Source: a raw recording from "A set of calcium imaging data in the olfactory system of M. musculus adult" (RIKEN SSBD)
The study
In vivo two-photon calcium imaging of the adult mouse olfactory system, from sensory neurons to mitral/tufted cells, comparing activity during nasal airflow and during odors at several dilutions.

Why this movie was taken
It is one trial of a concentration series with valeraldehyde, benzaldehyde and blank trials. The mouse is tracheotomized, with artificial sniffing at one cycle per 0.6 s (inferred). GCaMP3 (brighter when calcium rises) reports mitral/tufted cells, probably their dendrites in glomeruli (inferred). Odor: valeraldehyde 1:100, read from the file label. Both panels show the same 509 x 24 µm strip, 0.66 µm per pixel, enlarged 3x. Top: fluorescence in gray, fixed contrast, gamma 0.8, lightly smoothed. Bottom: dF/F against the mean of 48-53 s, 4 µm blur, detector offset not subtracted; black no change, red +30%, yellow +80%, white +150% or more, blue -25%, cyan -50%. 207 frames, 0.106 s apart, each the mean of 3 scans, cover 48.0-69.8 s of a 73 s recording. Stimulus times are not recorded; onset near 55 s is inferred from sampled trials of the series. No motion or bleaching correction; no sniff trace.

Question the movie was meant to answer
Does fluorescence along the strip change around the odor period, and if so where, when and in which direction?

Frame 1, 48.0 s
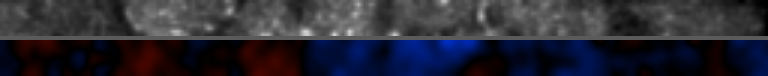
The olfactory bulb is resting before the odor, its glomeruli unevenly active. In a glomerulus, axons of sensory neurons that express the same odorant receptor release glutamate onto the apical dendrite tufts of mitral and tufted cells, which carry the signal to cortex, while local periglomerular and short-axon interneurons can excite or inhibit them. GCaMP3 here probably reports calcium in those tufts: the finely textured, rounded domains, tens of micrometres across and parted by dim gaps, fit neighbouring glomeruli, the gaps perhaps being interneuron-rich borders or vessels.

Because the mouse breathes through a tracheotomy, the pump sets nasal airflow. From other work, airflow alone can drive some sensory neurons mechanically, so the tufts may pulse with each sniff even in clean air. Valeraldehyde, an aliphatic aldehyde, should add input through a subset of receptors, and inhibition could push other glomeruli down.

Now a run of adjacent central domains sits modestly below its own 48-53 s mean, while a few domains to one side sit slightly above. As this frame belongs to that baseline, these are spontaneous or sniff-linked fluctuations, or slight tissue movement, rather than an odor response. Whole domains shift together, which suggests tuft-wide input, though the blur would exaggerate this.

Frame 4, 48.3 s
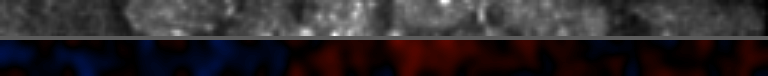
The resting glomeruli do not rise and fall together: calcium in the mitral/tufted tufts of the central domains probably climbed over these 0.3 s, while it slipped in the domains toward one end. The central run moved from modestly below its mean to slightly above, with the deepest-dipped glomerulus still low at 48.1 s and crossing about 0.1 s after its neighbours. The large domain, one of those toward that end, stayed slightly raised until 48.2 s, then eased just below its mean.

A swing lasting about half of the 0.6 s sniff cycle is what airflow-driven input would give if glomeruli are tuned to different sniff phases, as other work has reported. One half-swing cannot establish a rhythm, so repetition is the test. The bright puncta and domain borders hold their places, arguing against large sideways movement, but slight axial movement or noise could still contribute. No odor is expected yet.

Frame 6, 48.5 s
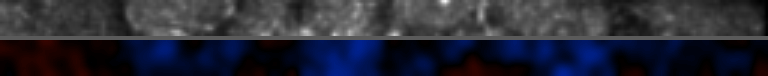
The central glomeruli give back their small rise, so calcium in their mitral/tufted tufts has probably gone down, up and down again within about half a second. That is close to one 0.6 s sniff cycle and strengthens the airflow reading, although one cycle still cannot prove a rhythm. The descent is staggered: one central glomerulus is near its mean by 48.4 s and clearly below it by 48.5 s, while its neighbour stays raised through 48.4 s and then falls close to its mean. The domain at one end drifts the opposite way, to slightly above its mean, and the large domain beside it stays low. Such offsets would fit different sniff phases.

The drop is fast for GCaMP3, which in other work typically takes several hundred milliseconds to decay. Bright puncta dim along with the surrounding tuft, as a slight focus shift would also produce, so tissue pulsation may contribute. This remains pre-odor baseline.

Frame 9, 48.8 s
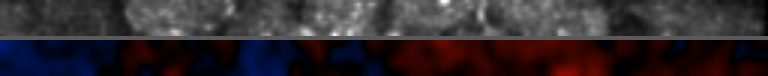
The resting bulb repeats its staggered rise, which makes sniff-locked input to the mitral/tufted tufts more likely than random fluctuation. The large domain toward one end leads, going from below its mean to slightly above by 48.6 s and fading by 48.8 s. The broad domain on the far side of center follows at 48.7 s, and the central glomerulus between them climbs back to about its mean. That glomerulus's neighbour, which was also slow to fall earlier, dips further before rising at 48.8 s. The end domain falls as the others rise, again in opposition.

The upswing comes about 0.5 to 0.6 s after the last, close to the 0.6 s sniff cycle, and the lags look similar. Different airflow sensitivity or local inhibition could probably set such phases. Tissue pulsing with the pump would share this period, though, and the steady borders do not exclude small axial shifts. The changes remain small, and this is still baseline.

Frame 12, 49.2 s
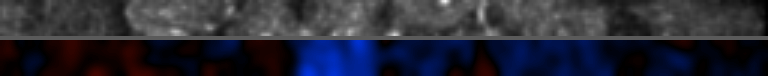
The resting glomeruli go through another staggered fall, about 0.6 s after the last, so the tuft signal is probably following the artificial sniff. The large domain toward one end drops first, by 49.0 s, then recovers to about its mean by 49.2 s, while the end domain again rises as the center falls. The central glomerulus sinks steadily to the strongest dip in the strip, while its neighbour stays raised at 49.0 s and only goes below its mean at 49.2 s. That repeats the earlier order: the central glomerulus falls before its neighbour.

The dip stops at the central glomerulus's dim borders, which favors a glomerulus-specific drop in calcium, as input wanes or local inhibition acts, over uniform sinking of the tissue. However, a bright punctum at its edge dims abruptly by 49.2 s, so a small focus or position shift may exaggerate the dip. This is still pre-odor activity.

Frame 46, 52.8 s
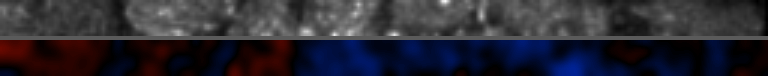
The bulb is still in its pre-odor rhythm. The low in the central tufts returns at 51.6, 52.2 and 52.8 s, matching the 0.6 s artificial sniff, and the pattern has not visibly changed in kind since 49.2 s. This makes sniff-locked activity more convincing than a chance run of swings.

Each cycle passes through the glomeruli in much the same order: the large domain rises at 51.7 and 52.3 s, the central glomerulus and its neighbour at 51.9 and 52.4 s, and the end domain is high again as the center falls. Several distinct phases bounded by domain borders are harder to explain by one rigid tissue movement, and probably reflect different airflow drive or local inhibition.

Strength varies, though: the central glomerulus rises weakly at 51.9 s and clearly at 52.4 s, and its present dip is shallower than at 49.2 s. Its puncta still brighten and dim with the tuft, so a small focus shift in step with the pump may contribute.

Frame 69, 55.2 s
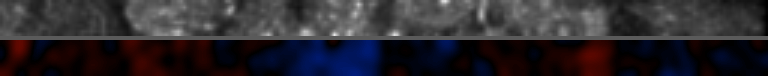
The bulb is still following the sniff, with no clear odor response at the inferred onset near 55 s. The large domain is raised by 54.0 s, the central glomerulus and the broad domain beyond it by 54.1 s, and the neighbour between them by 54.3 s; all are down by 54.5-54.6 s as the end domain rises. The next cycle repeats much of this, with the neighbour again lagging at 54.8 s and the central tufts peaking at 54.9 s, 0.6 s after their last peak.

These central peaks average about +15%, reaching +20-25% in places, but the second is already building before 55 s and is below the mean again by 55.1-55.2 s. Valeraldehyde-driven input should instead add to successive sniffs and probably outlast one cycle, given GCaMP3's slow decay. Odor may not yet have reached the epithelium, or these glomeruli may be poorly tuned to it. Only the broad domain's far edge is slightly raised at 55.2 s, a little ahead of its usual sniff rise. The fast central collapse, with puncta dimming too, keeps pump-linked focus shifts possible.

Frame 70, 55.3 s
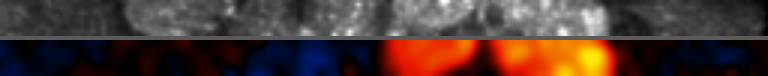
The odor response has probably begun: calcium surges in the mitral/tufted tufts of two neighbouring domains, most likely because valeraldehyde has reached sensory neurons feeding them. Within one 0.1 s frame, the central glomerulus's neighbour goes from about its mean to roughly +35%, and the broad domain beyond it to about +50-70%. Both brighten in raw fluorescence too. The broad domain's far edge is strongest and was already slightly raised at 55.2 s, so it may be a separate glomerulus.

The rise ends sharply at domain borders, sparing the gap between them, and most of the central glomerulus stays below its mean. A focus shift could hardly do this. That low is no deeper than its sniff troughs, so it is not evidence of lateral inhibition.

The broad domain was due to rise about now, but the neighbour usually lags it; strong odor input may have advanced it. Poor tuning does not fit these two domains.

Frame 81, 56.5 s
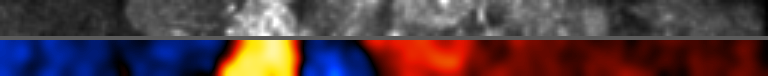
Valeraldehyde is probably now driving a strong, glomerulus-specific response. Mitral/tufted tufts between the large domain and the central glomerulus start to rise at 55.4 s, reach about +75% by 55.5 s and +130% or more near 56.0 s, and are still near +100% at 56.5 s. The first responders crest by 55.4-55.7 s, then subside: the broad domain to about +15%, its neighbour to about +30%. Receptor affinity, adaptation, or GABA feedback onto sensory terminals could set these time courses.

Most of the central glomerulus misses its sniff rise due near 55.5 s and sinks to about -15% by 56.5 s. Its side facing the early neighbour rises to +10-20% first and then fades, perhaps glow, shared dendrites or a separate tuft. The end domain falls from 55.5 s and the large domain only after 56 s. Inhibition through short-axon, periglomerular or granule cells is plausible. Lost excitatory drive is as likely: in another study, suppressed mitral/tufted calcium usually came with reduced glutamate input [PMC8059884].

A spot in the gap beside the broad domain flares near 56.0 s, perhaps a juxtaglomerular cell.

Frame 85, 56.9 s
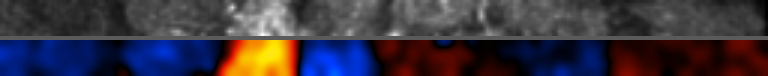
Excitation is receding from the odor-activated glomeruli at different rates. Calcium in the tufts of the central glomerulus's neighbour falls steadily from roughly +30% to just above its mean, mostly by 56.7 s, while the strongest responder holds near +100% through 56.7 s and only eases to about +70% by 56.9 s. Stronger or more persistent receptor input probably sustains it, though a larger GCaMP3 signal also takes longer to clear.

The broad domain passes slightly below its mean. Its far edge, among the first to respond, goes negative first, at 56.7 s, and most of the domain follows by 56.8 s, with a sharp limit against the domain beyond, which crests weakly at about +10% at 56.6 s. The early edge keeping its own timing supports a separate glomerulus. Adaptation or delayed inhibition could cause this undershoot, but a sniff trough is equally possible after 0.2 s.

The central glomerulus's low deepens and spreads to the side facing the early neighbour, while the large and end domains stay low. Sustained suppression would predict this, though the interval is shorter than one sniff.

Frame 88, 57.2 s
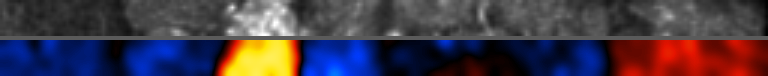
The strongest responder gets another sniff-timed push, and a late domain joins in clearly. Calcium in the strongest responder's tufts stops decaying at 57.0 s, at roughly +60%, and climbs to about +90% by 57.2 s. Decay followed by renewed rise suggests another sniff delivered valeraldehyde to receptors that have not fully adapted, so slow GCaMP3 clearance alone cannot explain its persistence.

The domain beyond the broad one goes from slightly raised to about +20-25%, mostly between 57.0 and 57.1 s, almost two seconds after the first responders. Its first weak rise, to about +10%, came half a second earlier, so this is probably a second and larger sniff pulse that is building. Lower receptor affinity, release from inhibition or slow facilitation could delay it. The rise stops sharply at the broad domain's far edge, which stays negative.

The first-responding neighbour settles near its mean. The central, large and end domains show no rebound while the strongest responder rises again; lows now longer than one sniff favor sustained suppression over a passing trough.

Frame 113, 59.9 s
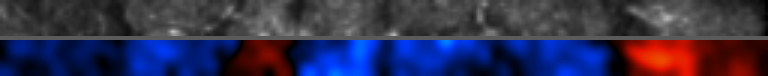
The bulb has moved from broad excitation to two sniff-paced domains amid sustained suppression. Tufts in the strongest responder pulse near 57.3, 57.8, 58.5 and 59.1 s on a falling base, from about +95% to +30%, and are near +10% by 59.4-59.9 s. Receptor adaptation, inhibition or odor offset (timing unknown) could end their drive. The late domain beyond the broad one grows meanwhile: its pulses peak near 57.7, 58.4, 59.0 and 59.5 s, reaching about +60% in its inner part and half that in its outer part, so it may contain two glomeruli.

The early-responding neighbour and broad domain stay negative through about four sniffs, so their undershoot is not a sniff trough. The central glomerulus holds at -20 to -25%. It, the large domain and both early responders have almost lost their sniff swing while the other two still pulse. The pump is evidently still running, so tissue pulsation cannot be the main source of the swings; airflow drive is suppressed in these glomeruli. In the blank trial the central glomerulus instead rises over these seconds, which makes bleaching or airflow alone poor explanations for its low.

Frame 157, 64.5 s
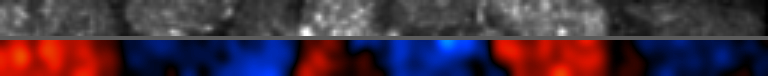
The bulb has largely reversed its response map, probably because odor drive ended: most domains switch between 61 and 62.5 s, and in other trials of this series, even the blank, glomeruli also switch near 61-62 s. The strongest responder returns to its mean by about 60.5 s and sinks to -15%. The late domain pulses up to about +70% until 62 s, then falls below its mean. The end domain crosses its mean at 61.6 s and stays near +20-30%. The central glomerulus regains its swing from about 61.4 s, growing to almost +20% at 63.9 and 64.4 s on the side facing the strongest responder. The early neighbour remains suppressed.

The broad domain starts pulsing at 62.2 s, reaching +45-60% at 63.5 and 64.1 s and about +15% between. It now peaks as the central tufts trough, whereas before odor the two rose together; the central, large and end domains keep roughly their old sniff phase, so the broad domain's timing has shifted.

Post-inhibitory rebound, disinhibition, or residual odor as receptors recover could lift these tufts. Recovery shows that bleaching cannot explain the earlier lows in the end, central and broad domains.

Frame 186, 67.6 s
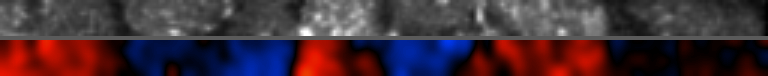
The bulb is partly returning to sniff-driven activity, as the rebound fades in the broad domain and more slowly in the end domain. Calcium in the broad domain's tufts still pulses about 0.6 s apart, but the peaks shrink from about +60% at 64.7 s to +35% near 66.5 s and +25% near 67.0 s, and the troughs now reach its mean, so both the sustained lift and the sniff-locked drive are waning. The end domain eases from about +25% to +15-20%. The central glomerulus takes over, its peaks reaching about +30% from 65.6 s on, mostly on the side facing the strongest responder.

Other tufts regain their rhythm: the large domain rises above its mean near 66.7 and 67.3 s, and the early-responding neighbour briefly reaches its mean near 66.5 and 67.2 s. The neighbour now peaks about 0.3 s away from the central glomerulus, close to opposite phase, whereas before odor it followed within 0.1 s. Both early odor responders have thus shifted by nearly half a sniff, while the central and large domains have not, which hints at a lasting change in their own input or inhibition.

The strongest responder stays near -15% with little swing, which fits lasting adaptation or local inhibition.

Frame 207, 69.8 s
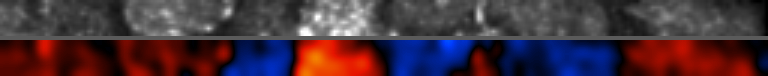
The bulb ends the movie with its sniff rhythm strong in the central glomerulus but its pre-odor map not restored. Calcium in the central tufts swings from near the mean at 69.0 s to +20% at 69.2 s on one side and +45% on the side facing the strongest responder, and peaks similarly at 69.8 s, one sniff later. That exceeds the roughly +15% pre-odor peaks, so airflow drive has probably met more excitable tufts or weaker inhibition.

The broad domain has lost its rebound and dips to about -10% as the central tufts peak, so the two remain out of phase. The large domain still leads the central one, as before odor, with peaks near +15%, and the late domain now rises to about +15-20% with each sniff. The early-responding neighbour peaks during the central trough and stays otherwise suppressed.

The strongest responder remains near -12%, suggesting lasting adaptation or inhibition; the blank trial shows no such decline, so bleaching is unlikely to explain it. Central puncta brighten with their tuft, but opposing neighbours, and the near loss of this swing during suppression, argue against pump-driven tissue movement as the main cause.

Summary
In the olfactory bulb, sensory axons excite mitral/tufted tufts within glomeruli, while local interneurons can inhibit them. GCaMP3 here probably reports calcium in those tufts. Before odor (48.0-55.2 s), neighbouring domains rose and fell by roughly 5-15% with staggered phases about every 0.6 s, which fits airflow drive from artificial sniffing.

At 55.3 s, two domains surged, cresting near +70-95% by 55.4-55.7 s. The strongest responder followed from 55.4 s, reached about +130% near 56 s, and decayed in sniff-timed pulses to its mean by about 60-61 s. The first responders fell below their means by 57-57.5 s. The central, large and end domains were suppressed, most domains almost lost their sniff swing, and a late domain pulsed with growing strength (56.5-62 s).

Between 61 and 62.5 s the map largely reversed: the end and broad domains rose and the central glomerulus swung again, while the strongest responder was suppressed. By 69.8 s the central glomerulus swung more strongly than before odor, so the bulb had regained its rhythm but not its original map. Adaptation and altered inhibition or excitatory drive probably all contribute.

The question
Yes, fluorescence changes around the inferred odor period, in both directions and glomerulus by glomerulus. Increases start at 55.3 s in the early-responding neighbour and broad domain, then in the strongest responder (55.4-60 s) and the late domain (56.5-62 s). Decreases begin in the end and central domains from about 55.5 s and in the large domain after 56 s, and by 57.5 s include the first responders. Later come rebound (from about 61.5 s, fading in the broad domain by 69 s) and lasting suppression (to 69.8 s).

The movie answers where, when and in which direction clearly, but the cause only partly, since odor timing and the sniff trace are missing. In a blank trial of the series the central glomerulus rises by about 12-15% on average from 56 to 61.5 s, a few others rise less, and nothing shows large surges or broad, lasting suppression. The strong changes are therefore probably odor-dependent, and bleaching is a poor explanation for the lows. Because the detector offset is not subtracted, true relative changes may be larger.

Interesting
1. The first responders are cut short. At 1:8100 valeraldehyde the same two domains pulse for about six seconds, whereas at 1:100 they fall below baseline within two, and the large domain, excited at 1:8100, is suppressed. In other work many mitral/tufted glomeruli respond non-monotonically to concentration, which modelling attributes to inhibition [PMC11908152]. Receptor saturation or depolarization block could also do this. I am confident of the contrast between these two trials, not of the cause. Imaging sensory terminals and glutamate in the same glomeruli would separate these.

2. Sniff phase shifts after odor in only some glomeruli: the broad domain and early neighbour move by nearly half a cycle, while the central, large and end domains keep roughly their old phase. In the blank the phases stay fixed. Whole-tissue movement cannot do this, so changed input, inhibition or residual odor is likelier. Repeats with a recorded sniff and faster odor clearance would test it.

3. The central glomerulus, suppressed during odor, later swings to about +45%, above its roughly +15% pre-odor peaks and mostly on the side facing the strongest responder. This could be post-inhibitory rebound, disinhibition or returning excitatory drive. I am tentative about the cause, since suppressed mitral/tufted calcium can also reflect reduced glutamate input [PMC8059884]. Silencing short-axon or periglomerular cells should weaken it if inhibition is responsible.

